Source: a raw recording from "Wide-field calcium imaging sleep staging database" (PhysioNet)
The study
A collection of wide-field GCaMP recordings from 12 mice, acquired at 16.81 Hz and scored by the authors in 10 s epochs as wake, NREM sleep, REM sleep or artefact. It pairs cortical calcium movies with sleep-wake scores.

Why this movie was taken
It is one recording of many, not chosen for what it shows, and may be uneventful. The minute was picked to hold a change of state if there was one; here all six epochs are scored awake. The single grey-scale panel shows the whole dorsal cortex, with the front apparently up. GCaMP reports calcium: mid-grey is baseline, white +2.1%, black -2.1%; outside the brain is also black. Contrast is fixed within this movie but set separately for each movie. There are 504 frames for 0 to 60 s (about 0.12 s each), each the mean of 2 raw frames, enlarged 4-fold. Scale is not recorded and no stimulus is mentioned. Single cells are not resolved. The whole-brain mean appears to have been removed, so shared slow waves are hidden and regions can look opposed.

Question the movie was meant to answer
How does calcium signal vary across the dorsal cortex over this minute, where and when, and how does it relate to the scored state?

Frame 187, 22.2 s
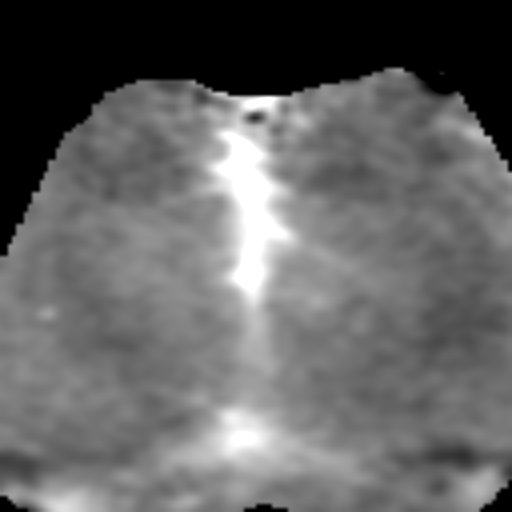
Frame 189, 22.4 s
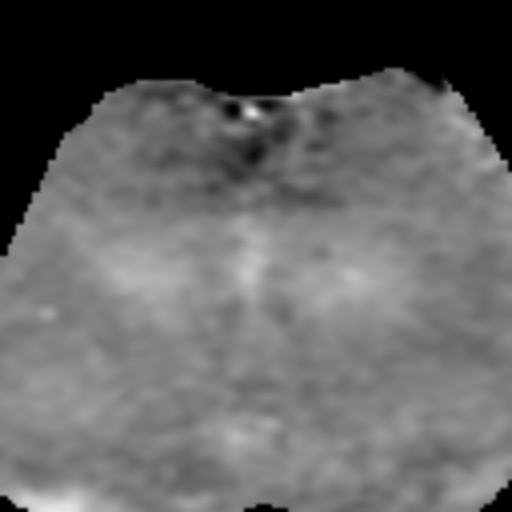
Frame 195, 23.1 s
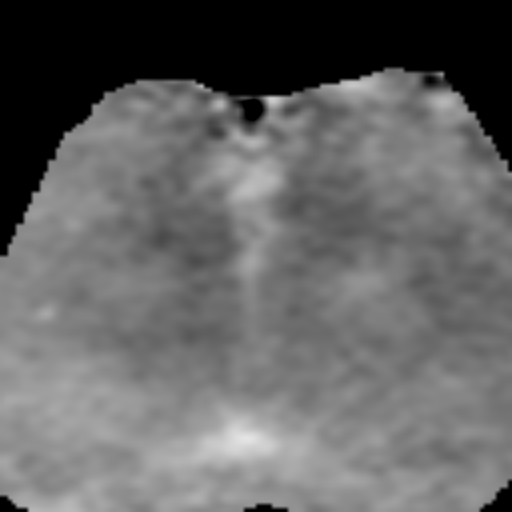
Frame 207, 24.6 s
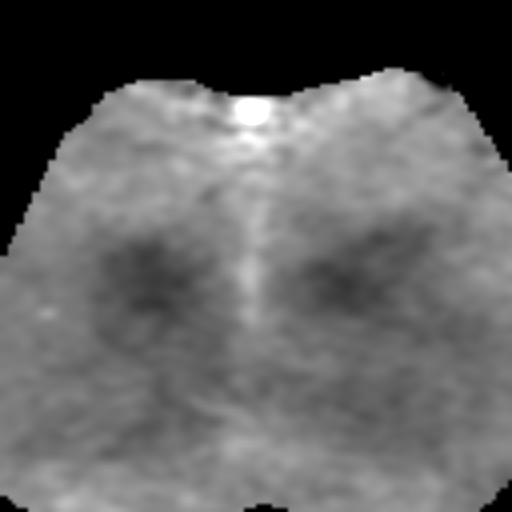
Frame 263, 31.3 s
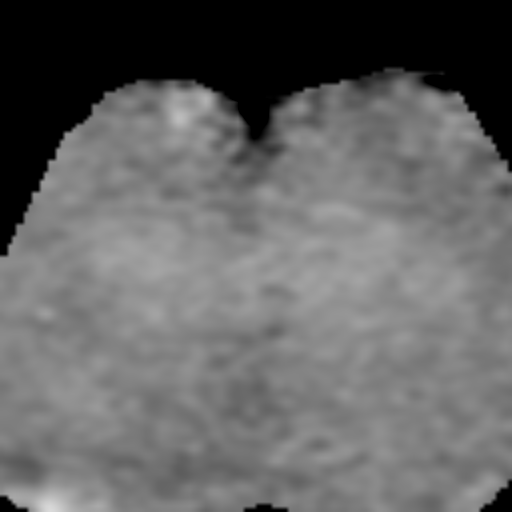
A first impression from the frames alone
Frontolateral rises often come shortly before limb sensorimotor rises, as a front-to-back sequence. The notes describe these rises separately, but in order they look linked. Left frontolateral cortex is high at 20.5 s before the limb rise at 22.1 s, fainter bilateral rises at about 30 s precede 31.0 s, 37.1-38.9 s precedes 39.6 s, 47.8 s precedes 48.5 s, 52 s precedes 53.8 s, and 54.4-54.6 s precedes 55.9 s. When limb cortex rises, frontal cortex is often low. Face, mouth or whisker movement leading into limb or body movement could give this order, as could a wave through motor and sensory networks. No behaviour is shown. The first limb rise at 4.5 s has no obvious frontolateral precursor, the leads vary from under one to about 2.5 s, and the 18.5 s and 43.6-45.1 s rises lead to nothing as promptly. Mean removal can exaggerate the opposition, but it does not by itself impose a lead.

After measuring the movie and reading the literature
Front cortex lead over limb cortex mostly fails
In this one waking minute the front-side cortex tends to rise or fall about 1.5 seconds before the limb area behind it, but limb rises follow front-side rises no more often than chance, the one-way lead is not specific to that front area, and it was not clearly one-way in any of five other recordings.

The tests the claim most needs either failed or could not be run. Behavioural alignment and analysis before mean removal are impossible here. The test of rises came out at chance: 8 of 13 limb peaks were preceded by a frontolateral peak, 8 of 13 were followed by one, and 6.9 were expected to be preceded (p=0.32). Across all six movies 35 of 56 were preceded and 37 followed. The pairs the first reader listed exist, but equally many run the other way.

What is seen is a lagged correlation in this minute. Frontolateral signal resembles limb signal 1.3 s later (r=0.31), and hardly the reverse, beyond phase-randomised surrogates. The pixels that follow are bilaterally limb-shaped. Lows pair at least as strongly as highs.

It is not specific to frontolateral cortex. A more medial frontal site leads limb cortex with more asymmetry, and holding that site constant removes the frontolateral asymmetry. Three apparent movement bouts contribute: frontal cortex falls while limb cortex rises, then limb cortex sinks. Without them the correlation is 0.16 and the asymmetry is not significant. Two of six 10 s blocks carry most of it.

It repeats poorly. Of five other recordings, one (fc7, same mouse) has a positive lag beyond chance, and none has a clearly one-way lead. fc7 becomes symmetric when re-referenced to posterior cortex. fc3 leans the same way; the other three Ms12 movies pooled are borderline. fc12 and Ms7 are negative, and Ms1 is symmetric; all five pooled are null. One minute has limited power: an injected effect of 0.35 was missed half the time.

Processing could contribute. The mean was removed, and contrary to the first reader this can impose a lead: a simulation gave 0.29 between independent regions. The focal map and the re-referenced main movie argue against it as sole cause. Frame averaging is too brief to matter; excerpting one minute does matter.

I therefore favour a wide frontal-to-limb lag in this minute, built substantially from movement-like bouts. Face movement leading limb movement is untested, and a travelling wave is unlikely. The nearest paper opened, from the Culver group, reports anterior leads of 0.06 s or less under anaesthesia and none awake. The record says nothing on this. A 1-2 s awake order was not found in print, but that is not evidence that it is real. The claim extends to one minute of one mouse.

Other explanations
1. Real second-scale face-then-limb behavioural ordering in this mouse (about 15%). For: one-way lag p=0.003, limb-focal map, a positive lag in fc7. Against: event test at chance, not FL-specific, one-way in 0 of 5 other movies.
2. Chance and selected pairing (about 15%). For: listed pairs ignore equal numbers of following peaks (8 and 8 of 13); pooled other movies null. Against: surrogate p<0.01 for the whole trace.
3. Mean removal (about 5% as main cause). The first reader's claim that it cannot impose a lead is wrong in general: in a simulation it produced r=0.29 between independent regions. Against: limb-focal map, and r 0.27 after posterior re-reference in main. In fc7 the re-reference removed the asymmetry. The unprocessed mean is unavailable.
4. Delayed blood-volume signal (about 4% as main cause). Haemoglobin lags calcium by about 0.65 s in PMC5648115; midline flashes show vascular or motion signal. Against: limb-shaped bilateral focus. Not testable here.
5. Continuous front-to-back travelling wave (about 1%). The lag is over 1 s; published delays are 0.06 s or less.

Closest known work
Nearest opened: PMC5648115 (passages; Culver group). Same: GCaMP widefield, global-signal regression, anterior somatomotor areas leading posterior ones. Differs: lead of 0.06 s or less, delta band, ketamine/xylazine, and described as not present in awake mice. Left as new: only a 1-2 s lag in one awake minute, not shown to be specific or general.
PMC8385384 (opened passages): bilateral sensorimotor flow structures in two spontaneous movement bouts of an adult mouse. Same: awake spontaneous sensorimotor activity. Differs: passages read report no face-before-limb lag.
PMC8285666 (not opened; abstract opening): orofacial sensorimotor cortex transiently reduced in cued delayed licking. Same: region-specific fall. Differs: trained task.
PMC12136752 (opened, only 2,240 characters available and no match; abstract opening): forelimb-orofacial area for food handling. Same: mouth-limb coordination. Differs: perturbation during feeding.

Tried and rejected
Repeated frames: rejected, all distinct. Averaging pairs of frames (0.12 s) is too short to create a 1.3 s lag (inference). Excerpting matters: one minute, with two of six blocks carrying most of the effect. Mean removal can create such a lag but is an unlikely sole cause here. A single dominant block: leaving any one out keeps r 0.24-0.35. Sensitivity: a delayed copy injected at weight 0.2, 0.35 and 0.5 was found in 8, 20 and 37 of 40 runs, so single-minute nulls are weak evidence. One-way prediction is inconsistent across movies: FL to limb in main, fc12 (p<0.005) and Ms7 (p=0.015), but limb to FL in Ms1, and neither in fc3 or fc7; in fc12 and Ms7 the lagged correlation is negative. Partialling a correlated frontal site (zero-lag r 0.49) may also remove some true FL signal. Several filters and statistics were tried, so single p values near 0.05 should be discounted. Ms1 and Ms7 regions were placed by eye. Cannot be run here: video or EMG alignment, analysis before mean removal, haemoglobin channels, all twelve mice.

